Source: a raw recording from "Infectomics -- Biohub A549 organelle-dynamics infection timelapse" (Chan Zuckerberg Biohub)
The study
The archive films live A549 human lung adenocarcinoma cells carrying fluorescent organelle reporters, in 3D over time on the Mantis label-free and light-sheet microscope, uninfected or infected with Zika or dengue virus. With this marker pair, four dengue fields (well B2) and four uninfected fields (well B1) were filmed.

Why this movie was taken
It is one dengue field (MOI 5) of a systematic collection for following organelle and cell changes during infection; it was not chosen for what it shows. Top panel: light-sheet fluorescence, green = H2B (nucleus), magenta = CAAX (plasma membrane). Bottom panel: label-free phase of the same field, one plane. No channel shows which cells are infected. 125 frames, 10 min apart, from 3 h to 23.67 h after infection (taking the archive's 'hours post perturbation' as the first frame); 0.191 µm per pixel. Fluorescence is a projection that may not span the cells' full depth, reduced in size, with gamma 0.7 and fixed contrast; the brightest parts can saturate. Bleaching, drift and focus are not corrected. Fields of one well may overlap, so they are not independent replicates.

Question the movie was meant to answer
Do the shape, behaviour, nuclei and membranes of cells in a dengue-exposed well change over this period, and if so how and when, compared with uninfected cells?

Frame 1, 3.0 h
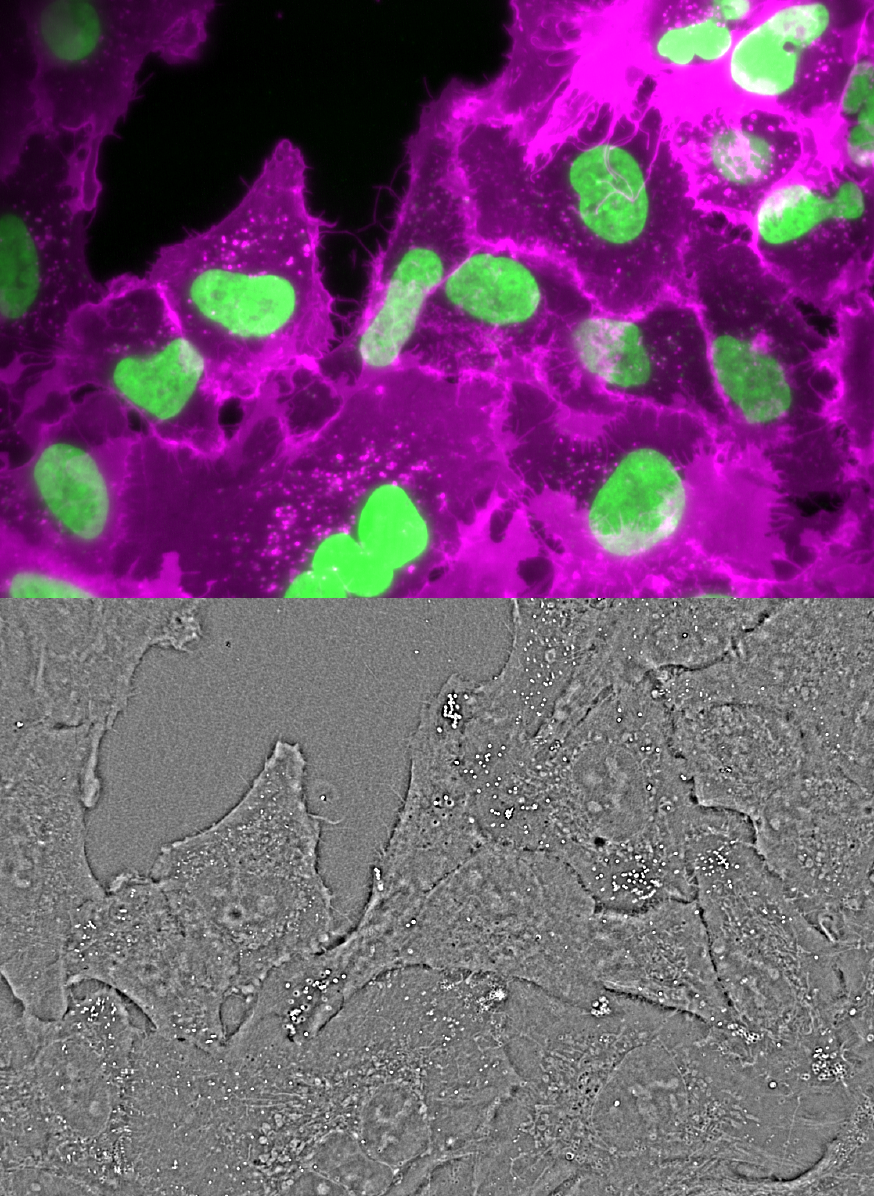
These A549 cells, lung adenocarcinoma cells with alveolar type II-like traits, form a flat, migratory epithelial sheet. H2B marks chromatin, so it reports nuclear shape and division; CAAX, a lipid-anchored tag, marks the plasma membrane and the internal membranes exchanging with it. In other work, dengue enters by endocytosis, releases its RNA from acidified endosomes and replicates on remodelled ER, with progeny usually appearing from roughly 12 to 24 h. At 3 h, infected cells should therefore be at entry or early translation, before much visible damage. The experiment asks whether shape, motility, nuclei or membranes change afterward, though no marker identifies infected cells.

For now the sheet looks healthy and adherent. Cells are well spread around an open gap, with filopodia and thin edges facing it, and neighbours overlap in ruffled, interdigitating borders. CAAX puncta cluster near some nuclei, probably endosomes or Golgi-derived carriers, while refractile granules in phase are probably lipid droplets or lysosome-related bodies. All clearly visible nuclei are in interphase, without condensed mitotic or fragmented apoptotic chromatin. Several are lobed or dumbbell-shaped, and one large cell seems to hold clustered nuclei; such irregularity is common in this aneuploid line and, this early, is probably not viral. CAAX patches over nuclei likely reflect overlying membrane in the projection.

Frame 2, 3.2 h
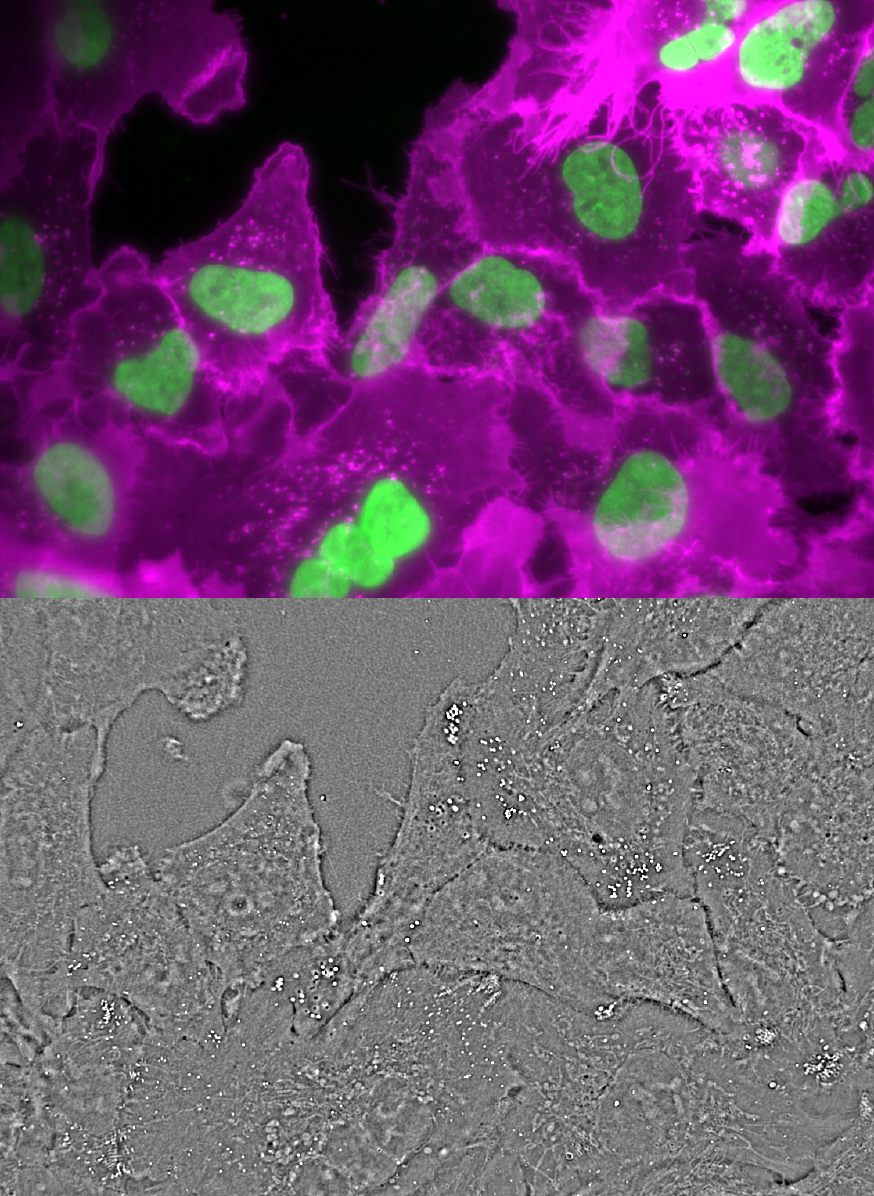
The sheet is actively exploring and closing its gaps, mostly by actin-driven protrusion. The cell at the upper left of the open space has pushed out a broad lamella with a thick, CAAX-rich rim that is granular in phase, probably a ruffle where Arp2/3-branched actin pushes membrane forward. Below it, a neighbour has raised a smaller rounded protrusion. Cells around the large multinucleate one have spread over several small holes between them, while filopodia crossing the cleft have been rearranged or withdrawn. Ten minutes is typical for this turnover in migrating A549 cells, so it needs no viral explanation.

The CAAX patches over nuclei have shifted independently of the chromatin, which supports overlying membrane. Puncta in the multinucleate cell have also redistributed, probably by microtubule-based transport. The elongated nucleus beside the cleft has lost its waist, suggesting elastic relaxation as forces on it changed. No nucleus shows mitotic condensation or fragmentation.

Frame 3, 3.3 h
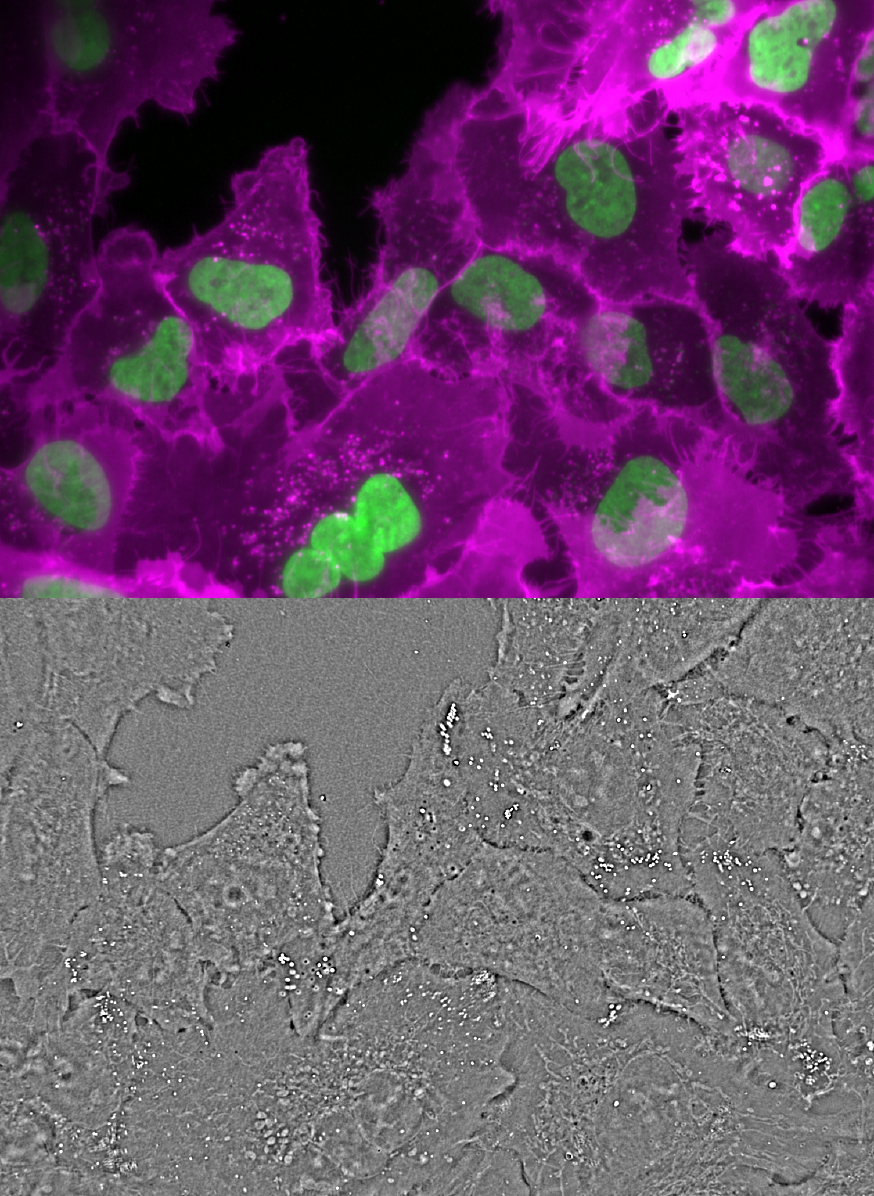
The sheet keeps testing its free edges, and some of what it gains lasts. The upper-left cell's thick ruffle has collapsed, leaving a thin, spiky margin, yet this margin still lies about 3 to 5 µm beyond its 3.0 h position. The fold was probably unanchored branched actin that disassembled, while the flat lamella beneath it had already gained adhesion. Meanwhile the triangular cell has broadened its tip with a small lobe, and the cell along the gap's left side has put out a short spike.

Neighbours also move over or under one another: CAAX-rich membrane now covers more than half of the large nucleus at lower right, with a jagged, finger-like front. This is probably an overlapping lamella advancing while the chromatin beneath stays intact. In the strongly CAAX-labelled cell at upper right, vesicles have left their tight cluster over the nucleus and scattered, consistent with motor-driven endosomal traffic.

The multinucleate cell's chromatin now resolves as several rounded, touching lobes. No mitosis or nuclear fragmentation is visible, and nothing here requires infection.

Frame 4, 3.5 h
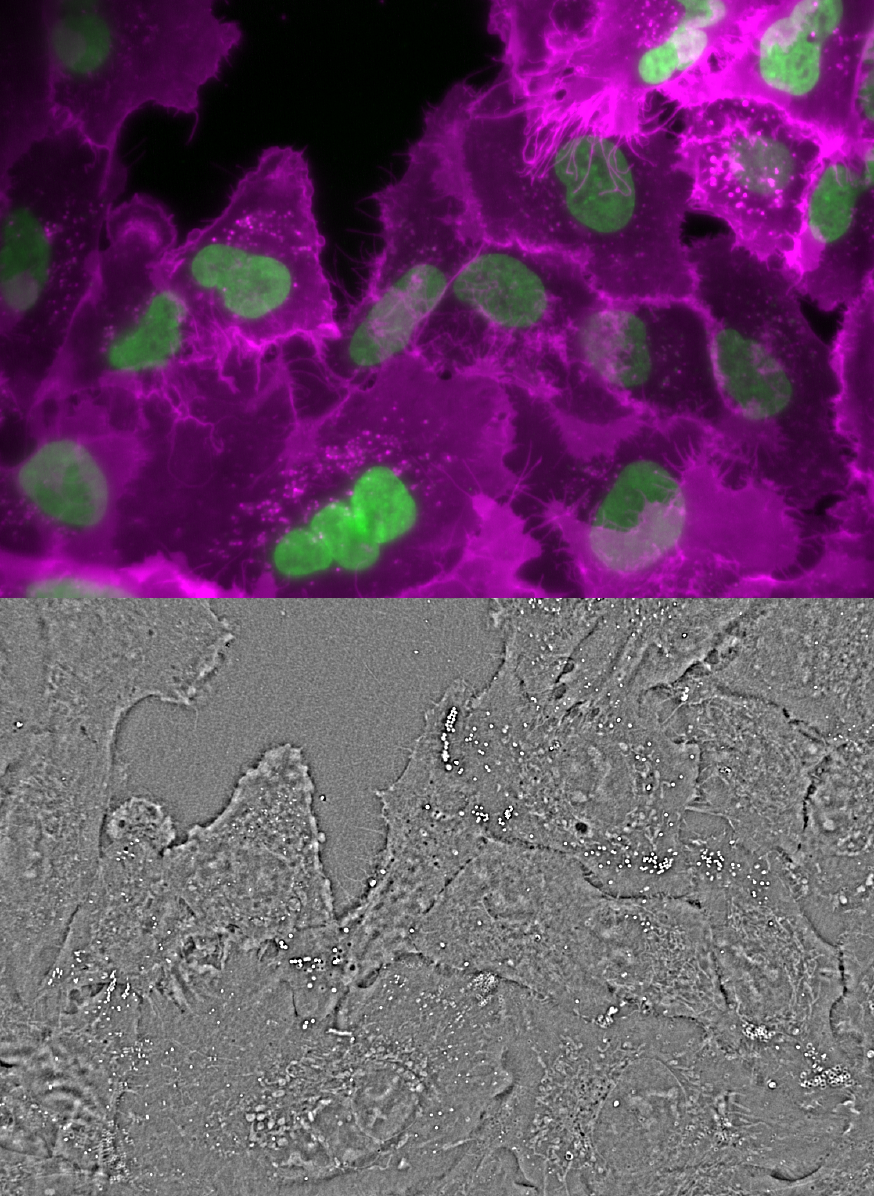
Cells are now pulling back from their neighbours as well as pushing forward, and withdrawing edges leave thin membrane tethers. The triangular cell's rear, a ruffled overlap at 3.3 h, has drawn toward its nucleus and left branching CAAX-rich strands over the cells behind. These are probably retraction fibres, membrane held at old adhesions while actomyosin contracts the rear. Its nucleus has shifted slightly toward the gap and its notch has deepened, but the tip lobe has withdrawn, so the front gained no ground.

The strongly CAAX-labelled cell at the top now drapes long, looping strands over its neighbour's nucleus, either retraction fibres or long dorsal filopodia. The rounded protrusion at the gap's left has become a ring-like, granular ruffle, probably membrane folding upward with weak adhesion. The overlap on the lower-right nucleus has receded slightly, so that advance was not sustained.

Chromatin remains interphase throughout; this is ordinary edge turnover, with no identifiable dengue effect.

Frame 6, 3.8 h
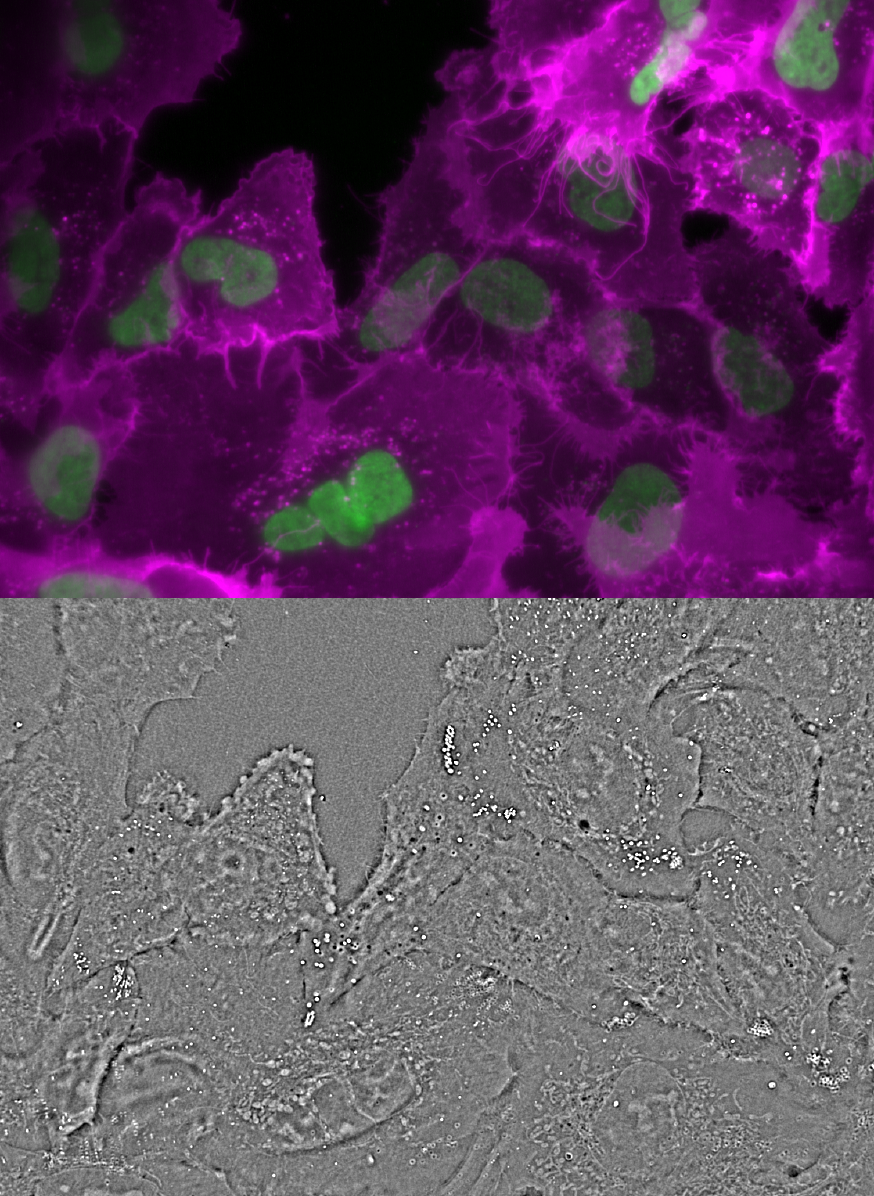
The strongly CAAX-labelled cell at the top is climbing over its neighbour. Its dense membrane front now covers the upper part of the neighbour's nucleus, its own lobed nucleus has stretched in the same direction, and its looping strands reach further ahead. Strands carried forward by an advancing cell fit long dorsal filopodia better than the retraction fibres offered as an option at 3.5 h.

The triangular cell has nearly finished pulling in its rear. The branching strands there thinned over the first ten minutes and now remain as a few short spikes on a smooth, CAAX-rich margin, probably as old adhesions released and actomyosin tightened the edge. Its nucleus has become kidney-shaped, likely bent by these forces. The ring-like ruffle beside it has flattened into a broader lobe.

Next to the multinucleate cell, an overlapping lamella has shrunk to a narrow tongue. Chromatin remains interphase, and the general H2B dimming may be bleaching or focus rather than a viral effect.

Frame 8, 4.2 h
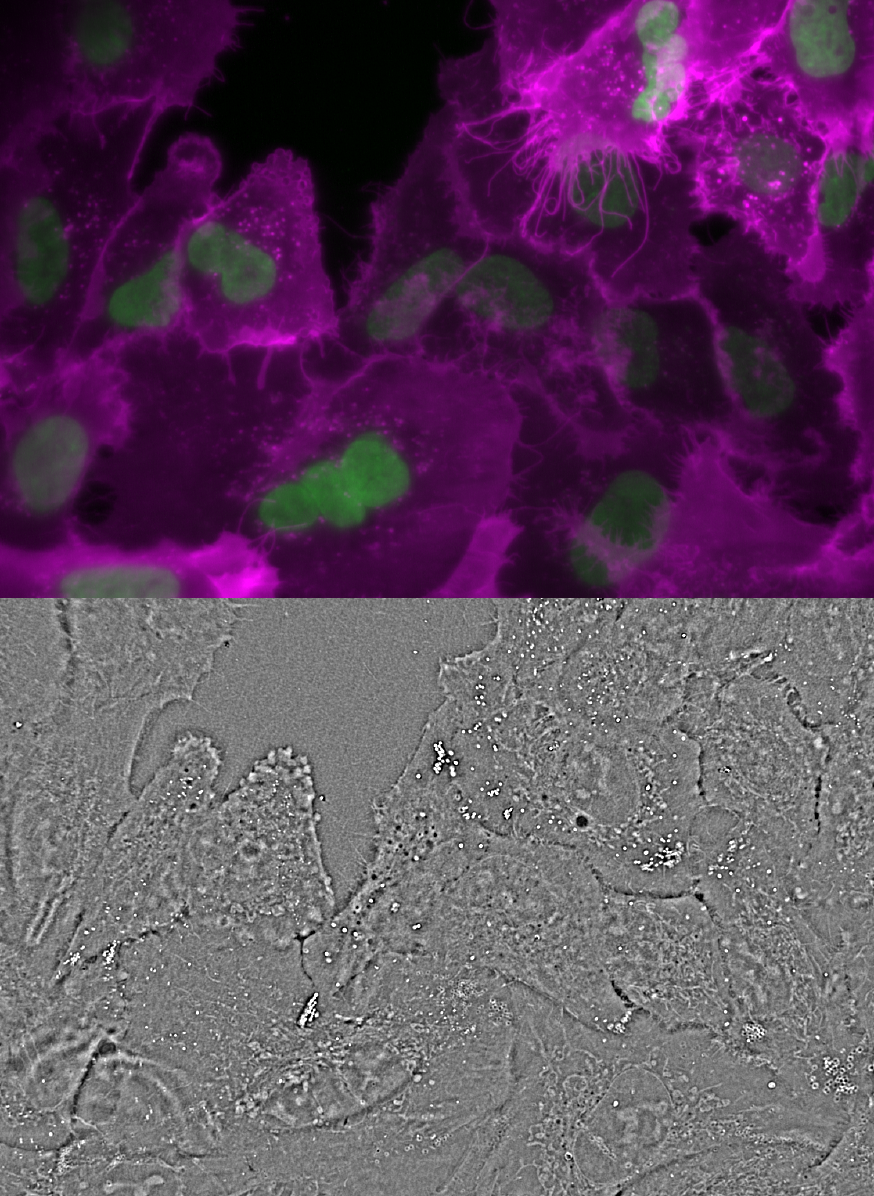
The cell left of the triangular one has turned its low, unsettled ruffle into a real protrusion. It rounded up first and then extended into the gap as a lobe with a CAAX-rich, folded tip, granular in phase. Branched actin has probably now been coupled to some adhesion, since this push gained ground over two frames, although the triangular cell's own tip hardly moved.

The climbing cell at the top has paused. Its dense front has not moved further over the neighbour, its lobed nucleus has become more upright, and its looping strands have straightened into a fan. Straightening suggests tension between anchored tips and a contracting body, so retraction fibres again compete with dorsal filopodia, and the preference stated at 3.8 h was too firm.

The overlap on the lower-right nucleus continues to recede, and that nucleus has elongated as cover was lost. Near the lower-left nucleus, which shifted outward, small gaps have opened between cells. Chromatin stays interphase; nothing points specifically to dengue.

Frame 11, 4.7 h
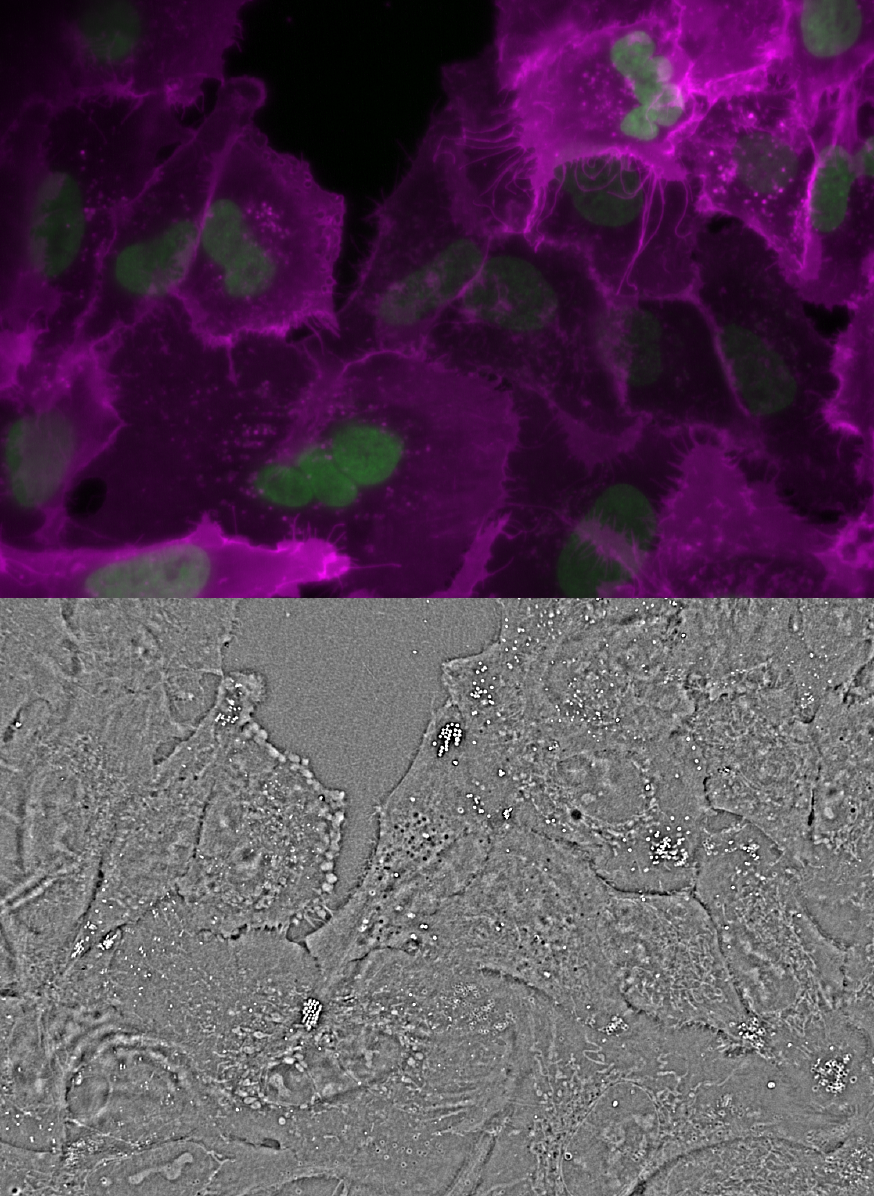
The cells flanking the gap are now gaining ground. The triangular cell has changed its direction of protrusion: its pointed tip widened, a ruffle appeared on the side facing the cleft by 4.5 h, and that side then spread into a broad, granular front. Branched actin has probably shifted to this edge, and the nucleus has narrowed as the body reshaped. Its left neighbour's lobe kept extending until it met the upper-left cell, pinching the inlet between them into a small hole that is now nearly closed. This supports the earlier reading of a productive protrusion.

Near the bottom edge, a strongly CAAX-labelled cell rounded its front, then pushed it over or under its neighbours, its nucleus following. The climbing cell instead shows a smooth, concave margin with fewer strands, some apparently merged. That suggests contractile tension and favours retraction fibres.

The multinucleate cell's lobes remain intact. Chromatin stays interphase, and further dimming of both markers suggests bleaching or focus rather than dengue.

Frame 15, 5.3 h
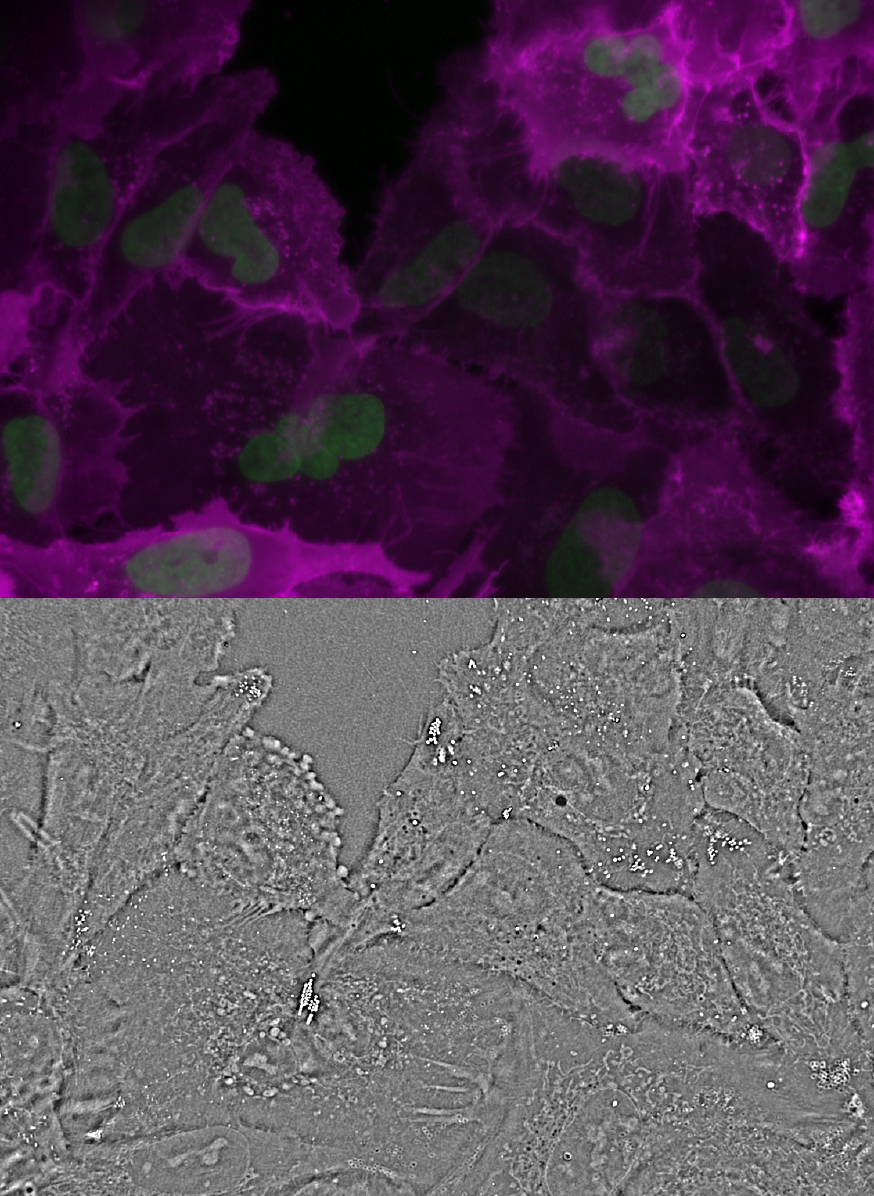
The triangular cell is now bridging the narrow end of the gap. The spiky corner nearest the cleft lengthened by 5.0 h and became a rounded foot by 5.3 h, touching or overlapping the opposite cell, while its broad gap-facing edge gained little. That edge carries a row of small CAAX-outlined rings, which are bead-like in phase. They are probably blebs or tiny ruffles without firm adhesion. Fine strands trail from its opposite margin, and its nucleus has a deeper notch, consistent with contractile or confining forces.

The strongly CAAX-labelled cell at the bottom migrated steadily. Its blunt front narrowed and put out long filopodia, then spread again as its nucleus followed. The small hole near the lower-left nucleus closed.

The climbing cell has lost most of its strands and its nuclear lobes have rearranged upward, more consistent with retraction than climbing. A CAAX patch has intensified over the multinucleate cell's intact lobes, either overlying membrane or clustered perinuclear vesicles. Chromatin remains interphase, with no identifiable dengue effect.

